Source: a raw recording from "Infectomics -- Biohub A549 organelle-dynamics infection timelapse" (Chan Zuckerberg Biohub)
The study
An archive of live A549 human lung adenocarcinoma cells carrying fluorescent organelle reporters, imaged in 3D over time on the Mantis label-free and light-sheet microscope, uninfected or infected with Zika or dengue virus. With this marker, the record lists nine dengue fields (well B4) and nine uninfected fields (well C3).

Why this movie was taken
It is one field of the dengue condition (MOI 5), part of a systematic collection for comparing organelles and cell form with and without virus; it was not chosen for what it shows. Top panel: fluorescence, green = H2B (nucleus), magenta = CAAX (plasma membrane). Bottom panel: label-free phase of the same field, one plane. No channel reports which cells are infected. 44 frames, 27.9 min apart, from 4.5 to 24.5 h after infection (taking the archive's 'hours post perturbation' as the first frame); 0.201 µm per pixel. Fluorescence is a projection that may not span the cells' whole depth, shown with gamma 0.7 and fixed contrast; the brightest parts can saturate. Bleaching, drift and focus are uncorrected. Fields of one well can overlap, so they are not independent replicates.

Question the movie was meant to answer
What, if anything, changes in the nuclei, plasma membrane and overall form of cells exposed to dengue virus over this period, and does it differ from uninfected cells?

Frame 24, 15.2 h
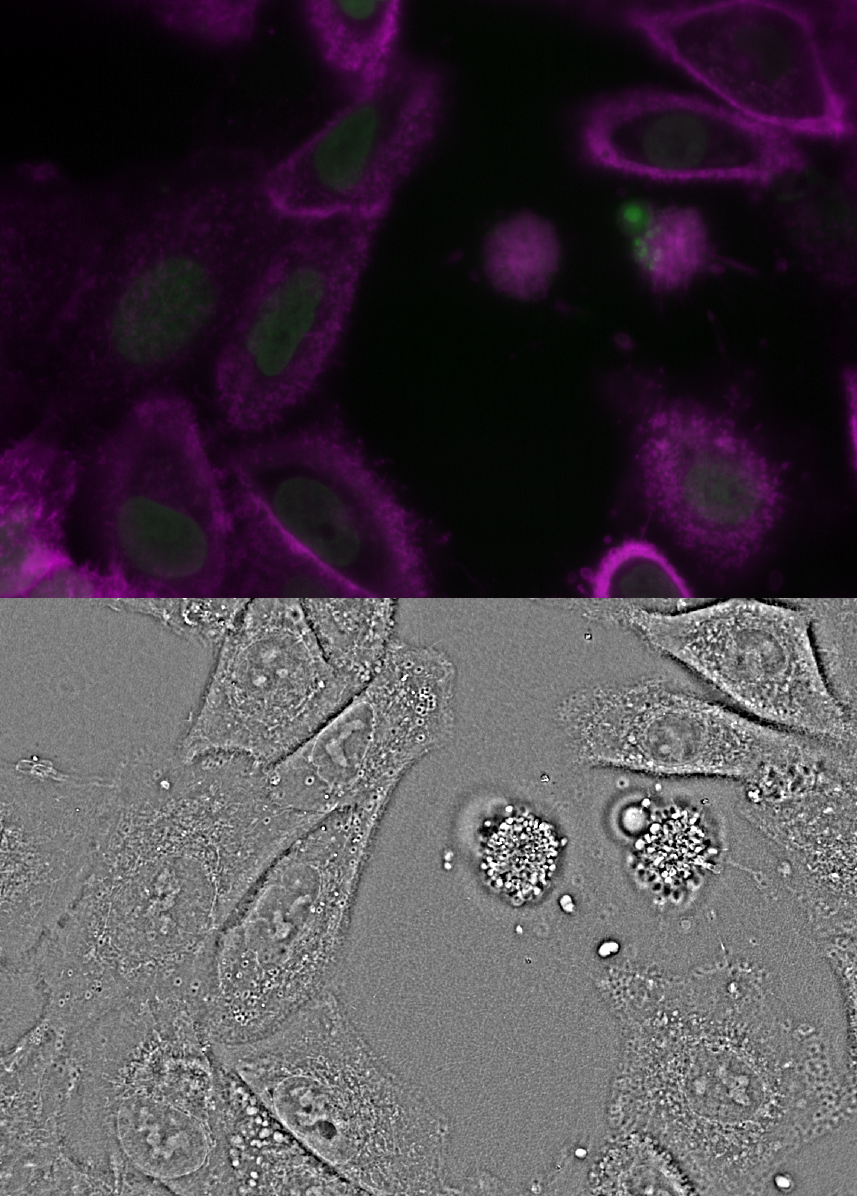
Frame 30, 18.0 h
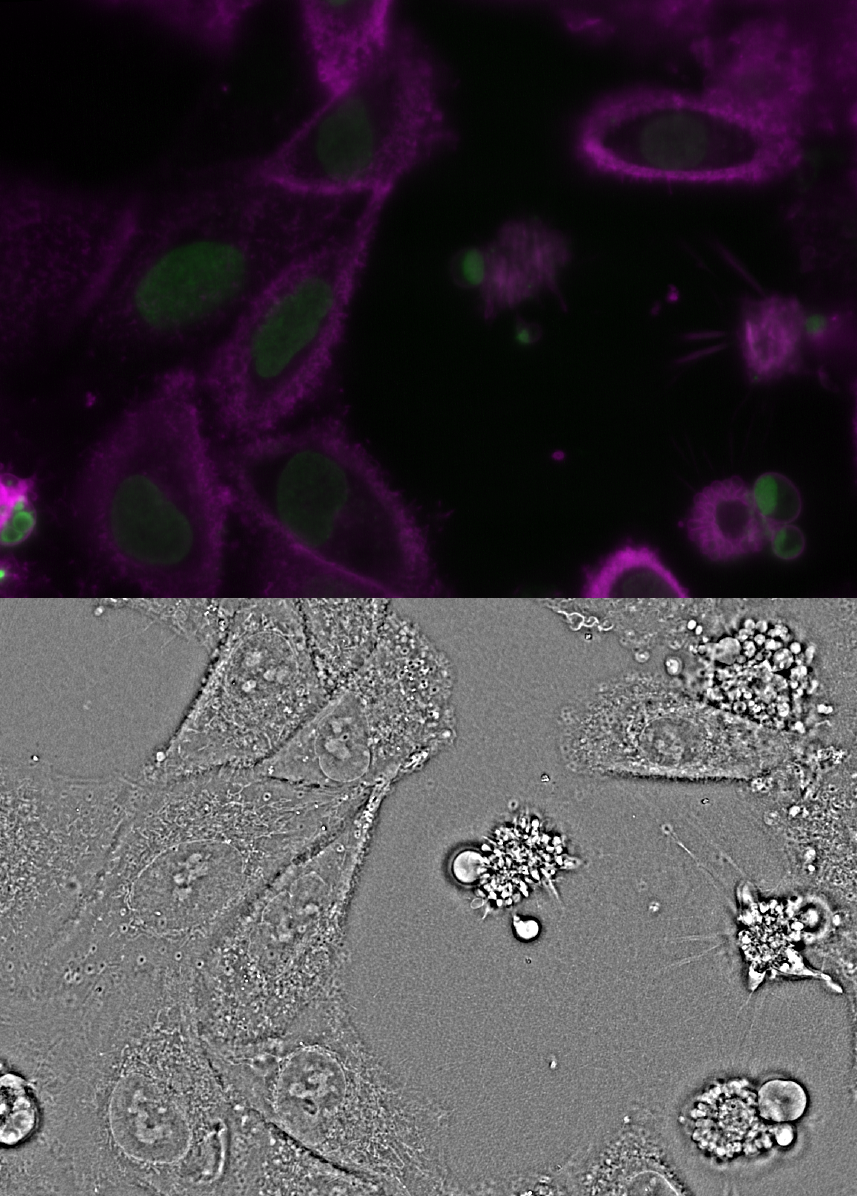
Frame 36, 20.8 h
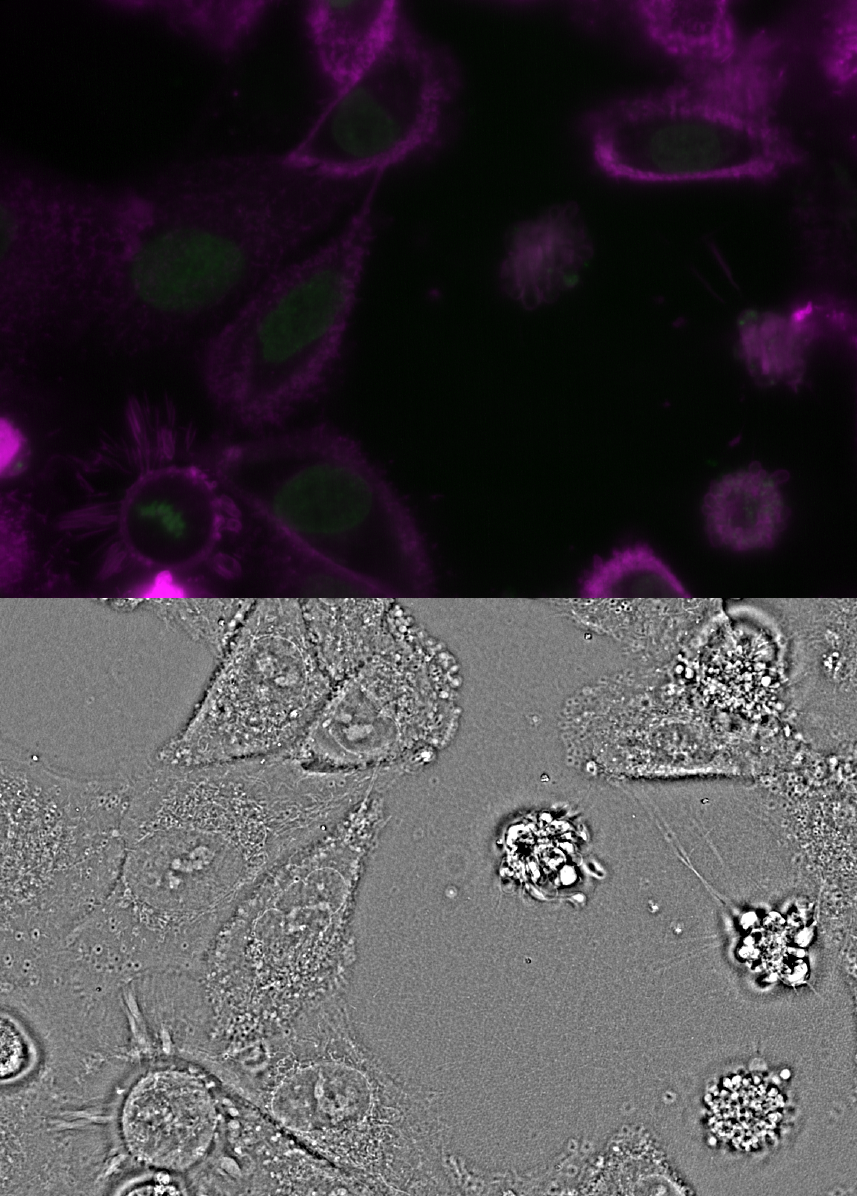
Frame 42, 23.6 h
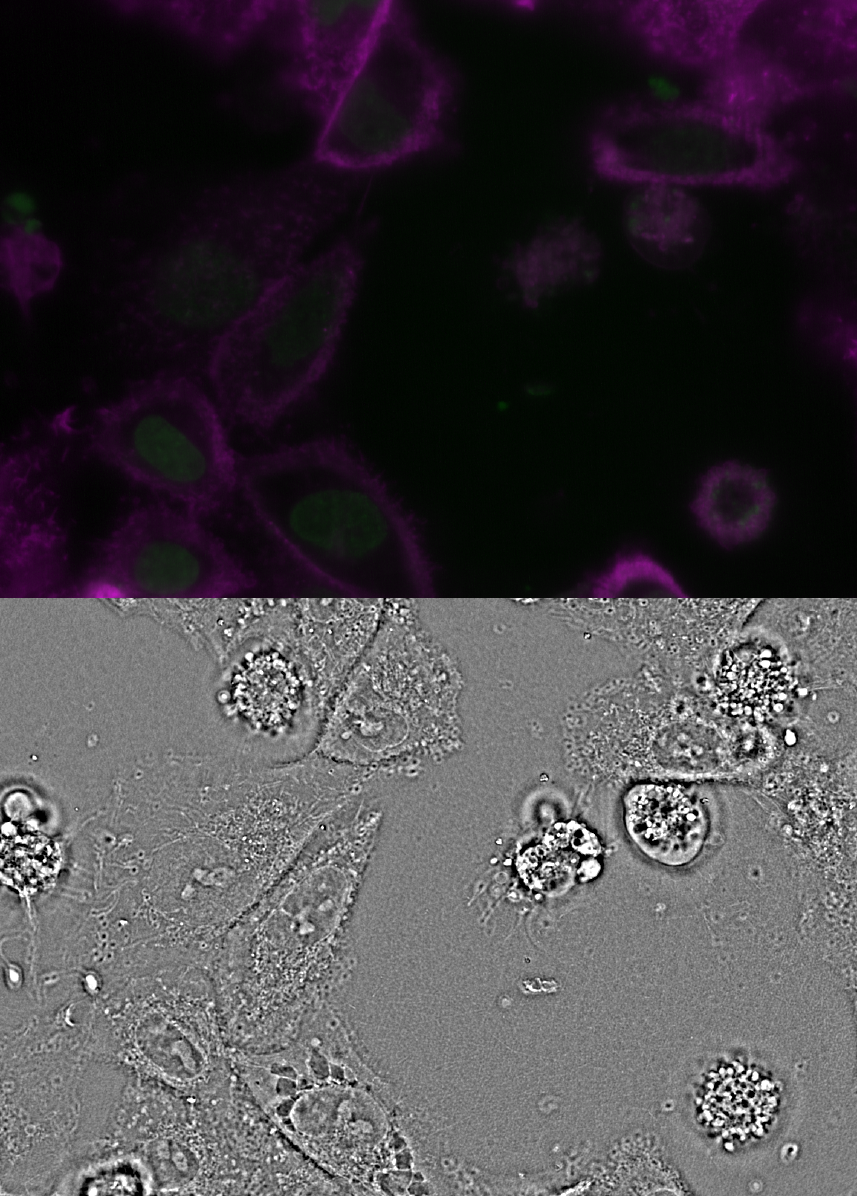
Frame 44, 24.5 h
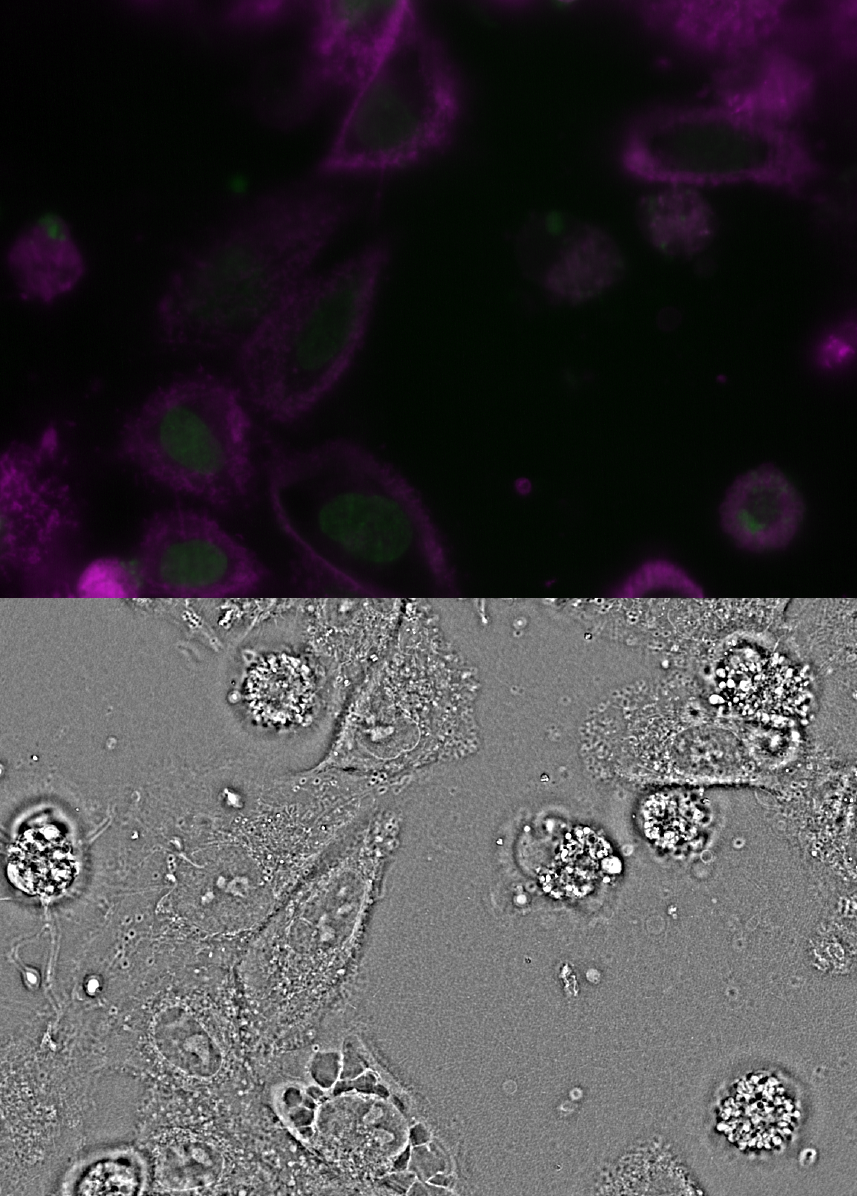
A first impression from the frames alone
Rapid large-scale vacuolation with intact chromatin, a second route to damage beside blebbing collapse. Seen: dark angular patches around the nucleus become packed, clear compartments with thin septa in under an hour, while the nucleus stays oval, H2B-positive and unfragmented and the CAAX rim stays closed. The other dying cells went from flat to a blebbed ball within one or two frames with no such stage. Inference: this may be swollen ER, endosomes or macropinosomes, so two cells in one well may fail by different mechanisms. The outcome is not seen because the movie ends.

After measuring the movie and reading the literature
Sudden vacuole swelling in two dengue-exposed cells
In a dengue-exposed well, two cells in four filmed fields suddenly filled with clear, thin-walled compartments beside the nucleus near the end of the recording; none was seen in two uninfected fields, which is too few to blame the virus.

What is missing comes first. There is no organelle or infection marker, no 3D stack and no later time point here, and my automatic detectors were too unspecific to measure absence. The finding is therefore a count: 2 cells in 4 dengue fields of one well, and 0 in 2 sparser uninfected fields viewed by eye. With 2 positive fields of 6, both controls would be negative by chance in 40% of draws.

Seen: a cell at the lower edge of the left-hand island looks ordinary until 23.1 h. In the next frame it contains angular, clear compartments on both sides of its nucleus, divided by thin strands of cytoplasm, and by 24.0 h they are packed. The low-phase area rose from 21-47 µm² to 85, 137 and 134 µm². The nucleus stays one smooth oval, and the membrane rim stays spread in the projection. In another field a second cell shows clear compartments at frame 43 that have joined into larger spaces by frame 44 (about 41 to 106 and 119 µm²).

Could processing make this? The fluorescence projection cannot: the compartments are seen in the phase image, a single plane. Phase reconstruction can exaggerate bright edges and dark fills, but neighbouring structures in the same frames look normal, and the pattern enlarges in place over three frames. One plane does not give the compartments' depth, and the projection may hide a membrane breach.

Not shown: that this is a second route to death. Two of 2 collapsing cells followed frame by frame went from flat to blebbed with no vacuoles in between. Against a separate route, the second vacuolated cell contracts internally within one frame, and its H2B object shrinks from 173 to 111 µm² and brightens from 16.4 to 25.6 while a neighbour dims, so 'intact chromatin' may fail there. Both events start within one frame of each other, near a field shift of about 16-20 px, so a shared late stress is possible.

ER or nuclear-envelope swelling is my preferred but untested reading. Zika-induced vacuolization with paraptosis-like features is established; the nearest paper opened shows it in human myoblasts, and dengue exposure vacuolates blood monocytes. What remains new is only the live timing, within 28 min, in 2 dengue-exposed A549 cells. ER-reporter wells and a later end point would decide it.

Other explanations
(1) Swollen endosomes, lysosomes or macropinosomes: large, thin-walled, phase-clear compartments fit; angular nucleus-hugging shape and onset in one frame weigh weakly against; 30%. (2) An early stage of the common rounding and blebbing collapse, not a second route: the second cell's body contracts and its nucleus shrinks and brightens within a frame, and 27.9 min sampling could miss such a stage elsewhere; against it, 2 of 2 collapsing cells followed frame by frame show no vacuoles in the frame before, and other collapses were not followed this way; 40%, compatible with any organelle of origin. (3) A late non-viral stress such as light dose, evaporation or stage disturbance: both events start at frames 42-43, near a field shift; the main event precedes the shift and the two controls show none at frames 42-44; 30%. (4) Gaps between lamellae, an overlying corpse, or a focus or reconstruction artefact: under 5% for the main cell, about 15% for the second, in a crowded region. Explanations overlap, so figures do not sum to 100.

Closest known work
Nearest paper opened: PMC7508361 (passages read): Zika virus in human myoblasts, caspase-independent, paraptosis-like vacuolization with ER changes at 48 h; differs in virus, cell, time, and no half-hour onset described in the passages read. PMC8121593 (passages read): dengue exposure vacuolates blood mononuclear cells at 24 h, 82.5% versus 24.1%; same virus, different cell, fixed smears. PMC9555206 (passages read): Zika-induced vacuoles in 217 of 247 (88%) infected neural progenitors. PMC5470047 (Zika, massive vacuolization; not in the open collection; known only through citing papers). PMC9640912 (keyword search only): live ER imaging in dengue infection; no match for vacuole, dilation or swelling. PMC12238333 (abstract only): thapsigargin balloons the perinuclear space; a drug, not a virus. Left as new: only the timed live onset, within 28 min, in 2 dengue-exposed A549 cells.

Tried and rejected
Two general dark-patch detectors over six movies were not specific: they flagged nucleoplasm, cell edges, corpses and droplets, picked up the main cell only weakly and did not list the second as a cluster; their counts are not evidence of absence. The selected clusters inspected showed no further vacuolated cell. Absence therefore rests on unblinded viewing of about 20 of 44 frames per field. This recovered both known cells, but early gaps are up to about 1.4 h in controls and longer in dengue fields, so short or reversed events could be missed. A tiled control distribution, the one quantitative control comparison attempted, returned nothing and was not repeated. Three other dengue and control fields on the list were not opened (the session limit is five). The reader's 'the other dying cells' was checked frame by frame for only 2 cells.

